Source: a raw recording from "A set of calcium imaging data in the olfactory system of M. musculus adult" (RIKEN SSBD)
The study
In vivo two-photon GCaMP imaging of the adult mouse olfactory system, from sensory neurons in the epithelium and their axon terminals to mitral/tufted cells in the bulb. The collection compares activity during nasal airflow (natural breathing, artificial sniffing or continuous flow) and during odors at several dilutions.

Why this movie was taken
It is one odor recording of many, in a living tracheotomized mouse: GCaMP3 in mitral/tufted cells (dendrites in glomeruli, inferred), hexanoic acid 1:100 (inferred from the file name), artificial sniffing every 0.6 s (inferred). Both panels show the same 509 x 509 µm field, 1.99 µm per pixel. Left: fluorescence in gray. Right: dF/F against the mean of 48-53 s; black no change, red to yellow to white increases, blue to cyan decreases. There are 88 frames, 0.429 s apart, from 39.9 to 77.3 s of an 81 s recording. Odor time is not recorded; onset near 55 s is inferred from other sampled trials of the series. A 3-frame running mean and blur limit fine detail; motion and bleaching are uncorrected, single sniffs are not resolved, and fast flicker or banding may be aliasing.

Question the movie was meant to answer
Does fluorescence in this field change around the odor period, and if so where, when and in which direction?

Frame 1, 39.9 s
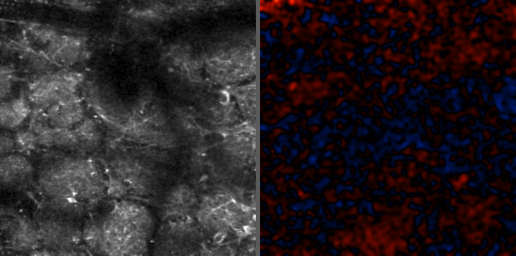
The field shows the glomerular layer of a living mouse olfactory bulb, where odor information passes from nose to brain. Each rounded patch of neuropil, roughly 70-130 µm across, is probably one glomerulus, filled with the dendritic tufts of mitral and tufted cells that express GCaMP3. Fine bright processes look like dendrites, and the small bright rings may be tufted-cell bodies with dye-free nuclei. The dark bands are probably surface vessels, whose blood absorbs light.

In other work, sensory neurons sharing one odorant receptor converge on one or a few glomeruli and release glutamate there. Depolarized mitral and tufted dendrites then admit calcium, which brightens GCaMP, while local interneurons can suppress neighbouring glomeruli. Airflow alone can also drive some of these inputs. The experiment asks which glomeruli hexanoic acid excites or suppresses on top of artificial sniffing.

At this moment the network is at rest with respect to odor, some 15 s before the inferred onset. The dF/F map is a weak mottle of rises and falls, with no glomerulus strongly active. Faint broad elevations near two edges and a shallow dip at a lateral edge could be ongoing or airflow-driven activity, but slow drift or tissue motion would look similar, since the reference period comes later.

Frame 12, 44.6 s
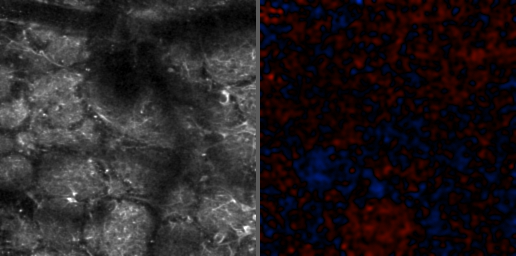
One glomerulus, the large bright one near the lower edge, holds slightly more calcium signal than it will in the later reference period. Its weak dF/F rise persists through these 5 s and comes to match the outline of its neuropil, so the lower-edge elevation I called broad looks specific to this glomerulus. Its mitral and tufted tufts probably share ongoing receptor input, perhaps driven by airflow. A slow change in focus could mimic this, but uniform bleaching would not single out one glomerulus.

A neighbouring glomerulus shows a patchy decrease by 44.6 s, barely present at 43.8 s. Less excitatory input or local inhibition could cause it, but so could motion, and one brief dip does not establish suppression. A glomerulus at the lateral edge brightens weakly and fades again, and the earlier dip at the opposite edge is gone. Resting activity is therefore uneven and fluctuating, a background that any odor response must exceed.

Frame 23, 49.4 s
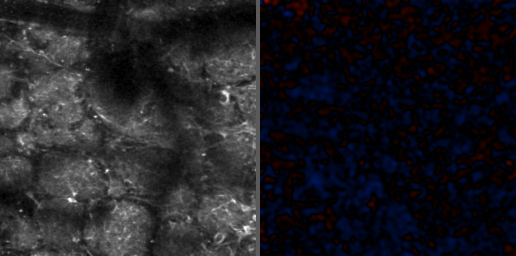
The network is still in its resting state, and no glomerulus holds a clear change in calcium. The lower-edge glomerulus loses its weak excess by 45.5 s and ends slightly below reference, so my earlier suggestion of shared ongoing input must be limited to a brief fluctuation; steady drive or focus drift would not have reversed so quickly. The neighbouring glomerulus mostly recovers from its dip, then falls weakly again, which argues against lasting inhibition. The dim glomerulus beside the lower-edge one rises faintly around 46.3-46.8 s and again at 48.5 s, then fades.

A spot about 10 µm across, the size of a small cell body, brightens at 46.8 s, peaks at 47.2-47.6 s, weakens at 48.1 s and is gone by 48.5 s. It is probably one neuron firing briefly and spontaneously: a single noisy scan would be spread evenly over three averaged frames, whereas this rise and fall spans four and needs at least two bright scans.

By 49.4 s shallow decreases spread across several glomeruli, suggesting a common cause such as a small focus change or a shared dip in activity; the tissue does not measurably shift sideways. These frames now lie within the reference period, so small deviations are expected.

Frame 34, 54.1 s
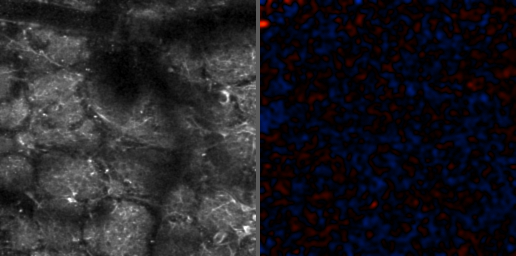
The network remains in its resting state just before the inferred odor onset, and no glomerulus has begun a sustained response. The glomeruli that dipped at 49.4 s reverse: a weak rise covers parts of them and their neighbours at 51.1-51.9 s, then is largely gone by 52.4 s. Glomeruli near the lower edge, on the opposite side, rise earlier, at 50.2 s, and then fall back. Such brief, staggered changes could be airflow-linked or spontaneous input reaching several glomeruli at different moments, but a small focus change or aliasing of the sniff cycle would look similar. The quick reversal argues against lasting inhibition.

The strongest change is a small spot beside a surface vessel at the tissue edge, which builds from 52.4 s, peaks at about 40% at 53.2-53.7 s and is fading by 54.1 s. It fills no glomerulus and brightens in place while the vessel border next to it stays still, so one active process or a small structure entering focus is likelier than sideways movement of vessel or tissue. A bright glomerulus at the lateral edge is slightly low at 53.7-54.1 s, as it was briefly around 51-52 s, too weakly to call suppression.

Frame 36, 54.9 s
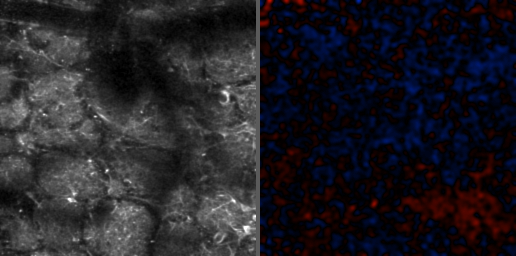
A weak rise appears in two adjoining glomeruli, the fibre-rich one near the corner of the field and its smaller neighbour, and could be the start of the odor response. It is only patchy at 54.5 s but covers much of both neuropils by 54.9 s, while the large bright glomerulus beside them stays near baseline. At about 5-6% it is no larger than the resting fluctuations of other glomeruli, such as the lower-edge one around 41-45 s, so size alone does not mark it as odor-driven. Hexanoic acid may be reaching sensory neurons whose axons excite mitral and tufted tufts here, but another airflow-driven or spontaneous fluctuation is as likely until the rise persists. The running mean blends in the following frame, so any true onset may be slightly later than it looks.

A thin branching extension of the rise leads toward the next glomerulus and may be a dendrite or a septum between glomeruli.

Elsewhere, a shallow decrease of a few percent spreads over much of the opposite half, including dim tissue near vessels. Inhibition could contribute, but its breadth across glomerular borders fits a small focus change or drift as well; sideways motion is too small to measure.

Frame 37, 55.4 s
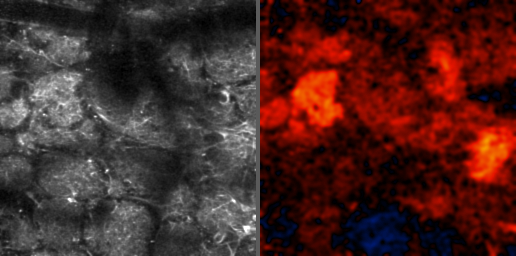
Hexanoic acid has probably now reached the sensory neurons, and the bulb answers with excitation in many glomeruli and a decrease in another. Within one frame interval, calcium signal jumps by about a third in the large glomerulus near the lateral edge and in one at the opposite edge. Both fill as whole neuropils with sharp borders, as expected if mitral and tufted tufts share receptor-specific glutamate input. Weaker rises of about 15-25% mark the small glomerulus beside the first, the one above it, a narrow one across the dark vessel area, the shaded central tissue and the glomerulus above the strongest one. The grayscale neuropil brightens too.

The large bright glomerulus at the lower edge falls below reference. Inhibition by interneurons recruited by active neighbours could do this, as could loss of ongoing input; bleaching alone would not be so local.

The pair that rose weakly at 54.9 s keeps rising, the smaller one clearly to about 15% and the corner one only to about 10%, little above the general rise. The first is therefore joining the odor response rather than ending a transient. The faint rise spreading even over dim tissue may partly be out-of-focus neuropil signal, but the tissue does not shift enough for sideways motion to explain it.

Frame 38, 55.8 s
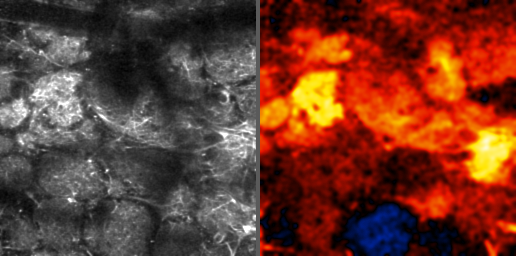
The odor response is strengthening and recruiting more neuropil. The two leading glomeruli, at opposite edges, reach about 70-90% within another 0.4 s, and the smaller glomerulus beside the first, the one above it, the narrow one across the vessel area and the glomerulus above the strongest one also gain much more. The pair near the lower corner climbs as well. The rise comes in near-equal steps, which is what averaging over three frames makes of one sudden onset, so the input may have arrived almost at once; a slower build-up over several sniffs cannot be resolved.

The shaded central tissue, already rising at 55.4 s, keeps gaining, strongest along its fibre-rich lower part and ending sharply against a dim neighbour that changes little. This border makes a real response in one or more vessel-shadowed glomeruli likely, although scattered light may still contribute.

The lower-edge glomerulus now stays below reference across nearly its whole outline. With excitation growing nearby, lateral inhibition of its tufts or their sensory input is plausible. Opposite changes within outlines that barely move rule out sideways motion as the main cause.

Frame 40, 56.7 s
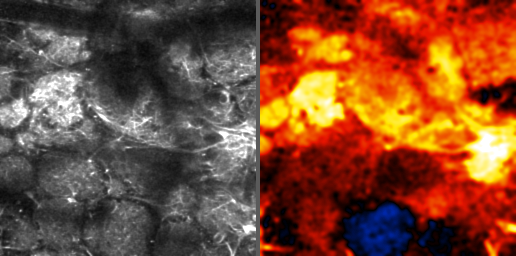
The odor response is moving from a fast rise toward a plateau in the glomeruli that led it, while the central tissue is still gaining calcium. The two leading glomeruli, the upper one and the narrow one across the vessel area climb until 56.2 s, then level off or ease slightly by 56.7 s. Glutamate-driven calcium entry may now be nearly balanced by clearance. Receptor adaptation or inhibition could also slow the rise, and display saturation may hide further gain in the brightest glomerulus.

The shaded central neuropil keeps strengthening through 56.7 s, so its input may be weaker or slower. Its signal now resolves into strands running toward the strongest glomerulus, and matching fibres brighten in the grayscale. These are probably mitral or tufted dendrites carrying calcium, which scattered light alone would not outline so finely.

The lower-edge glomerulus stays below reference without clearly deepening as excitation grows. Inhibition may have reached its limit, or little resting calcium signal remains to lose.

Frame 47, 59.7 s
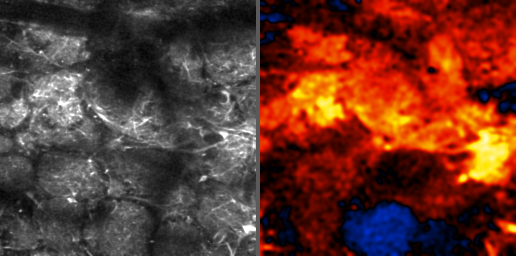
The excitatory response peaks and then begins to decay, while the decrease below reference deepens and spreads. The central neuropil gains calcium until about 57.5 s, later than the leading glomeruli, then joins their decline. The fall is uneven: by 59.7 s the small glomerulus beside the large lateral one has lost about half of its rise and the upper one about two fifths, whereas the strongest, at the opposite edge, has lost about a quarter. Receptor adaptation, growing inhibition or the end of the odor could each reduce the drive; bleaching may add to the fall but would not explain such unequal rates.

Beside the strongest glomerulus, a small cell-body-sized structure pulls ahead of the tissue around it from about 57.1 s and levels off near 59 s while its neighbour fades; its grayscale signal more than doubles. It is probably a tufted cell recruited about 2 s later than the glomeruli. The same cell rises with a similar delay in two other hexanoic acid trials of this field, which makes a chance focus shift unlikely.

The lower-edge glomerulus sinks from about 7% to 12% below reference between 57.1 and 58.4 s, so its decrease had not reached a floor at 56.7 s. It deepens while excitation is near or just past its peak, and its dim neighbour also shows a broader decrease. Inhibition building more slowly than excitation is plausible; lost ongoing input remains possible.

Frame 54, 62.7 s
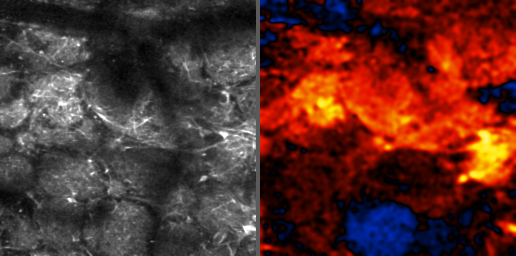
The response is now a sustained, slowly fading state. The two leading glomeruli and the central neuropil hold nearly steady until about 60.5 s, then ease, most clearly by 62.7 s. GCaMP3 signals usually decay within about a second once calcium entry stops, so activity this long after onset probably needs continuing input, from odor still arriving or lingering in the nose. The gentle decline fits receptor adaptation better than abrupt odor removal, though bleaching may add to it.

The large lateral glomerulus keeps its most active calcium signal in one lower subregion, which shrinks only at the end, so its tufts may not be driven equally. The probable tufted cell beside the strongest glomerulus also stays active.

The lower-edge glomerulus remains below reference with little change, so its suppression does not simply track the excitation. Weak rises in glomeruli between fade, and the surface-vessel band dips below reference; less scattered neuropil light, drift or changing blood absorption could explain that dip without neural inhibition.

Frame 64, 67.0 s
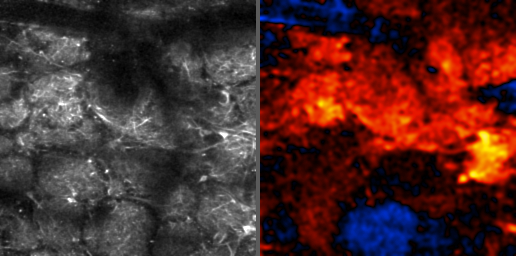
The odor response keeps winding down slowly and unevenly, some 12 s after the inferred onset, with no abrupt fall to mark the end of hexanoic acid input. Between 62.7 and 67.0 s the small glomerulus beside the large lateral one loses nearly half of its remaining rise and the large lateral one nearly a third, mainly across its upper part. The central neuropil, the strongest glomerulus and its probable tufted cell lose only about a fifth or less, and the glomerulus above the strongest one does not decline at all, holding near 30%. Each group of tufts therefore seems to follow its own balance of receptor adaptation, lingering odor and inhibition. In other work, odor habituation of glomeruli came mostly from the sensory neurons (PMC4585128), which would make such differences receptor-specific. The large lateral glomerulus could even be two adjoining glomeruli with different receptors, though uneven drive within one would look the same.

The lower-edge glomerulus stays below reference at nearly constant depth as excitation weakens. Steady bleaching alone should deepen it, so maintained inhibition or lost ongoing input remains more plausible. The dip along the surface vessel spreads a little, probably from less scattered light, drift or altered blood absorption.

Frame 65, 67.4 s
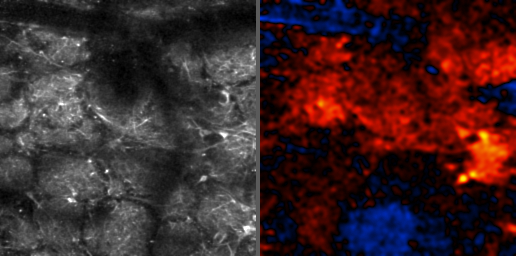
The odor response takes its first quick step down: within one frame interval, calcium signal drops together in the central neuropil, both lateral glomeruli, the upper glomerulus and the narrow one across the vessel area. The strongest glomerulus falls in the same step and loses most in absolute terms, from about 58% to 38%, although its core stays bright because it started highest. Such a shared step fits a sudden loss of sensory input better than receptor adaptation, so hexanoic acid may be leaving the nose. Only the glomerulus above the strongest one keeps most of its signal, perhaps because its drive is being removed less completely, and the probable tufted cell nearby stays bright or gains slightly.

The fall also reaches weakly signalling tissue between glomeruli and extends the dip beside the surface vessel, so less scattered light or aliasing of the sniff cycle could contribute; the tissue does not jump sideways. Only persistence would separate odor offset from a brief fluctuation.

The lower-edge glomerulus stays below reference without clearly deepening or rebounding, so its decrease does not yet follow this step.

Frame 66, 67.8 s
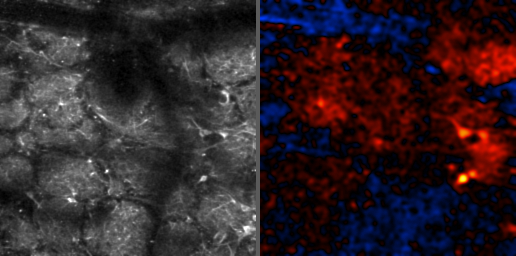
The odor response is now collapsing, as the second successive drop makes a brief fluctuation less likely and loss of hexanoic acid input more likely. The strongest glomerulus loses another large share of its calcium signal, to below 20%, and the large lateral glomerulus and central neuropil fall further alongside it. The glomerulus at the edge above the strongest one fades less, perhaps through more sensitive receptors or lingering odor. The small glomerulus beside the large lateral one has already crossed to about 6% below reference, so it is the first excited glomerulus to undershoot.

As the neuropil fades, two probable tufted cells stand out: the lower one stays bright, and an upper triangular one keeps its signal along with a tapering process. Cell bodies usually clear calcium more slowly than thin dendrites, although continued firing could also sustain them.

The lower-edge glomerulus now loses part of its decrease, so my remark that it does not follow the step needs revising: it may follow one frame later. Fading inhibition or returning ongoing input could explain this. Shallow decreases spread over its neighbours, where drift or less scattered light remains possible.

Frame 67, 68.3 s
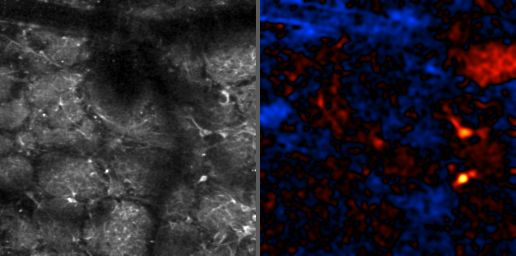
The odor response has largely switched off in the neuropil within about a second of the first step. Averaging over three frames would itself spread a sudden loss over this long, so the real fall may have been faster, as GCaMP3 can be once calcium entry stops. The strongest glomerulus is now barely above reference, the large lateral one keeps only fragments, and the central neuropil slips slightly below. Hexanoic acid removal remains the likeliest cause.

The small glomerulus beside the large lateral one, strongly excited early in the odor, swings to about 15% below reference as a compact patch. Bleaching would not single it out or act in a second, so lingering inhibition, loss of ongoing input or adapted sensory neurons are better candidates. The slight central undershoot alone could still be bleaching.

The glomerulus at the edge above the strongest one holds its signal with a sharp border, so its tufts are probably still driven, perhaps by residual odor on more sensitive receptors.

Both probable tufted cells stay bright, and the upper one's tapering process now stands out clearly, which favours continued firing over slow clearance from the cell body.

The lower-edge glomerulus is back near reference, with patchy small rises, supporting release from inhibition or returning ongoing input.

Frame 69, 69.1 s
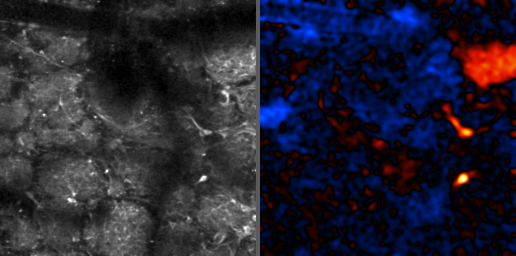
The glomerulus at the edge above the formerly strongest one now gains calcium, from about 18% to 32% within a second, while the rest of the odor response finishes collapsing. Its rise covers the whole neuropil within a sharp border, and the grayscale tufts brighten too. Residual odor decaying on sensitive receptors, which I suggested at 68.3 s, would explain slow fading but not, by itself, renewed gain. These tufts were already excited during the odor, so this may be an off-response on top of an on-response: they could be escaping inhibition, or their sensory neurons could be recovering from strong adaptation or depolarization block as hexanoic acid falls. In other work with synthetic dyes, only about 2% of responding glomerular regions had off-responses (PMC3578271).

The strongest glomerulus returns to about reference, while a faint patch persists in the dim glomerulus below the central neuropil. The upper probable tufted cell and its tapering process brighten, and the lower cell gains further, which again favours continued firing over slow clearance.

Several formerly excited glomeruli undershoot. The small one beside the large lateral glomerulus lies about 19% below reference, and the narrow one beside the rising glomerulus about 8% below. Local inhibition is possible, though lost ongoing input or light drift would also fit the weaker dip. The lower-edge glomerulus stays near reference.

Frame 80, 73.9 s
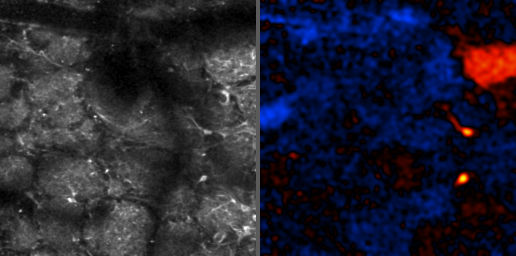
The bulb has settled into a lopsided after-state: most odor-driven neuropil is back near or slightly below reference, but the glomerulus above the formerly strongest one keeps its calcium signal. It gains a little further until about 70.4 s, stays near 35% until about 72 s and eases only slightly by 73.9 s. Nearly 5 s is too long for GCaMP3 decay alone, so its tufts are probably still being excited. This duration weakens a brief post-odor rebound; prolonged disinhibition, sensory-neuron afterdischarge or odor retained in the nose all remain possible.

The two probable tufted cells first strengthen, peaking around 70-71 s, then fall together between 71.3 and 73.0 s. The lower one loses about half of its signal and the upper one nearly a third, and the upper one's tapering process dims strongly. The lower cell regains a little by 73.9 s. A shared step after a long hold suggests that both cells lost part of a common drive rather than clearing calcium slowly.

The small glomerulus beside the large lateral one stays about 17% below reference as a compact patch. Lasting inhibition or lost airflow-driven input could explain it; broader shallow decreases elsewhere fit bleaching or drift as well. The lower-edge glomerulus dips weakly again at 73.9 s, too briefly to interpret.

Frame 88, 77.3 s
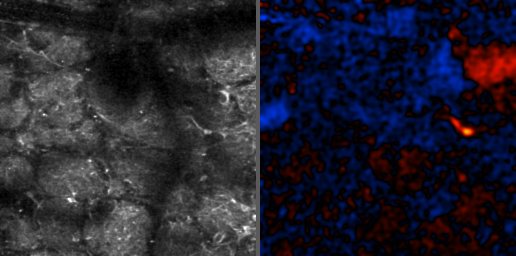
The lower probable tufted cell switches off, ending activity that outlasted the glomerular response by several seconds. It partly recovers until about 75.2 s, is still bright at 75.6 s, weakens at 76.0 s and is only about a tenth above reference by 77.3 s, and its body dims in the grayscale too. A drop this quick fits firing that stopped, followed by GCaMP3 decay, and argues against slow somatic clearance. A small focus shift could hide one cell, but its neighbours stay in view.

The upper cell dips to its minimum near 75.1 s, then rises again by 76.9-77.3 s, and its tapering process brightens with it, so its firing has not ended. The cells now move in opposite directions although they weakened together around 72 s. They probably share part of their drive, with separate inputs or intrinsic persistence deciding when each one stops.

The glomerulus above the formerly strongest one eases further, to roughly 20%, but stays clearly active, consistent with slowly waning drive. The small glomerulus beside the large lateral one remains suppressed at about 15% below reference. Faint rises spread across several lower glomeruli at 77.3 s, too diffuse to separate from drift.

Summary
In the olfactory bulb, sensory axons excite mitral and tufted cell dendrites within glomeruli, while interneurons can inhibit them. GCaMP3 reports the resulting calcium.

From 39.9 to about 54 s, under inferred artificial sniffing, glomeruli showed only weak, reversing fluctuations. From 55.4 s, close to the inferred odor onset, most upper and middle glomeruli gained calcium together, led by two at opposite edges. The shaded central neuropil rose from the same frame but more slowly, and signals peaked around 56-58 s. A pair near the lower corner, faintly raised at 54.9 s, peaked at 56.2 s and fell by about half or more within 2 s. The large lower-edge glomerulus fell below reference and deepened until 58.4 s, probably through inhibition or lost ongoing input.

Excitation then eased slowly and unevenly, perhaps through receptor adaptation. Between 67.4 and 68.3 s most neuropil signal collapsed, probably because hexanoic acid left, and the lower-edge glomerulus returned near reference. The small lateral glomerulus swung from excitation to 15-20% below reference and stayed low. One glomerulus, already excited by the odor, gained calcium again until about 70.4 s and stayed active to 77.3 s. Two probable tufted cells also outlasted most glomeruli. Both weakened together around 72 s; one switched off after 75.6 s, while the other remained active.

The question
Largely answered for this field. Fluorescence clearly changes, in both directions and at specific places. Whole glomeruli at opposite edges and the central neuropil increase from 55.4 s and remain high at 59.7 s, while the lower-edge glomerulus decreases within its own outline. Most excitation has faded by 68.3 s, but one glomerulus and one probable tufted cell remain active at 77.3 s. The tissue shifts sideways by less than half a micrometre, so lateral motion is not the cause, and bleaching would not give opposite, sharply bordered changes. Two other hexanoic acid trials of the same field repeat the 55.4 s onset, the collapse at 67-68 s, the lower-edge decrease, the small glomerulus's undershoot and the persistent glomerulus. This ties the pattern to the stimulus protocol. Attribution to hexanoic acid itself is probable but not proven, because odor times are unrecorded and there is no blank-air comparison. Diffuse weak decreases remain ambiguous, and single sniffs cannot be resolved.

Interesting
1. One odor-excited glomerulus gains calcium again as the others collapse (68.3-70.4 s), then stays active for about 7 s more. It also stays active after the collapse in the two other trials. It may be released from inhibition, or its sensory neurons may be recovering from block or firing on. The event is clear; the cause is uncertain. Image its sensory terminals across concentrations with measured odor offset, and block local inhibition.

2. Two probable tufted cells persist beside a glomerulus that has returned to reference. They weaken together around 72 s, then diverge, and in two other trials their late falls also run largely in parallel. Shared input from another glomerulus, plus cell-specific persistence, could explain this. Confidence is moderate for persistence, low for cell type and mechanism. Trace their dendrites and record their spikes.

3. Suppression takes two forms. The lower-edge glomerulus is suppressed during the odor, at nearly constant depth after 58.4 s while excitation wanes, and recovers at the collapse. The small lateral glomerulus is excited first and suppressed only afterwards, for at least 9 s. Inhibition, or loss of ongoing airflow-driven input, could explain either. Confidence is high for the patterns, low for the causes. Pause the airflow, image their sensory terminals and block GABA receptors.

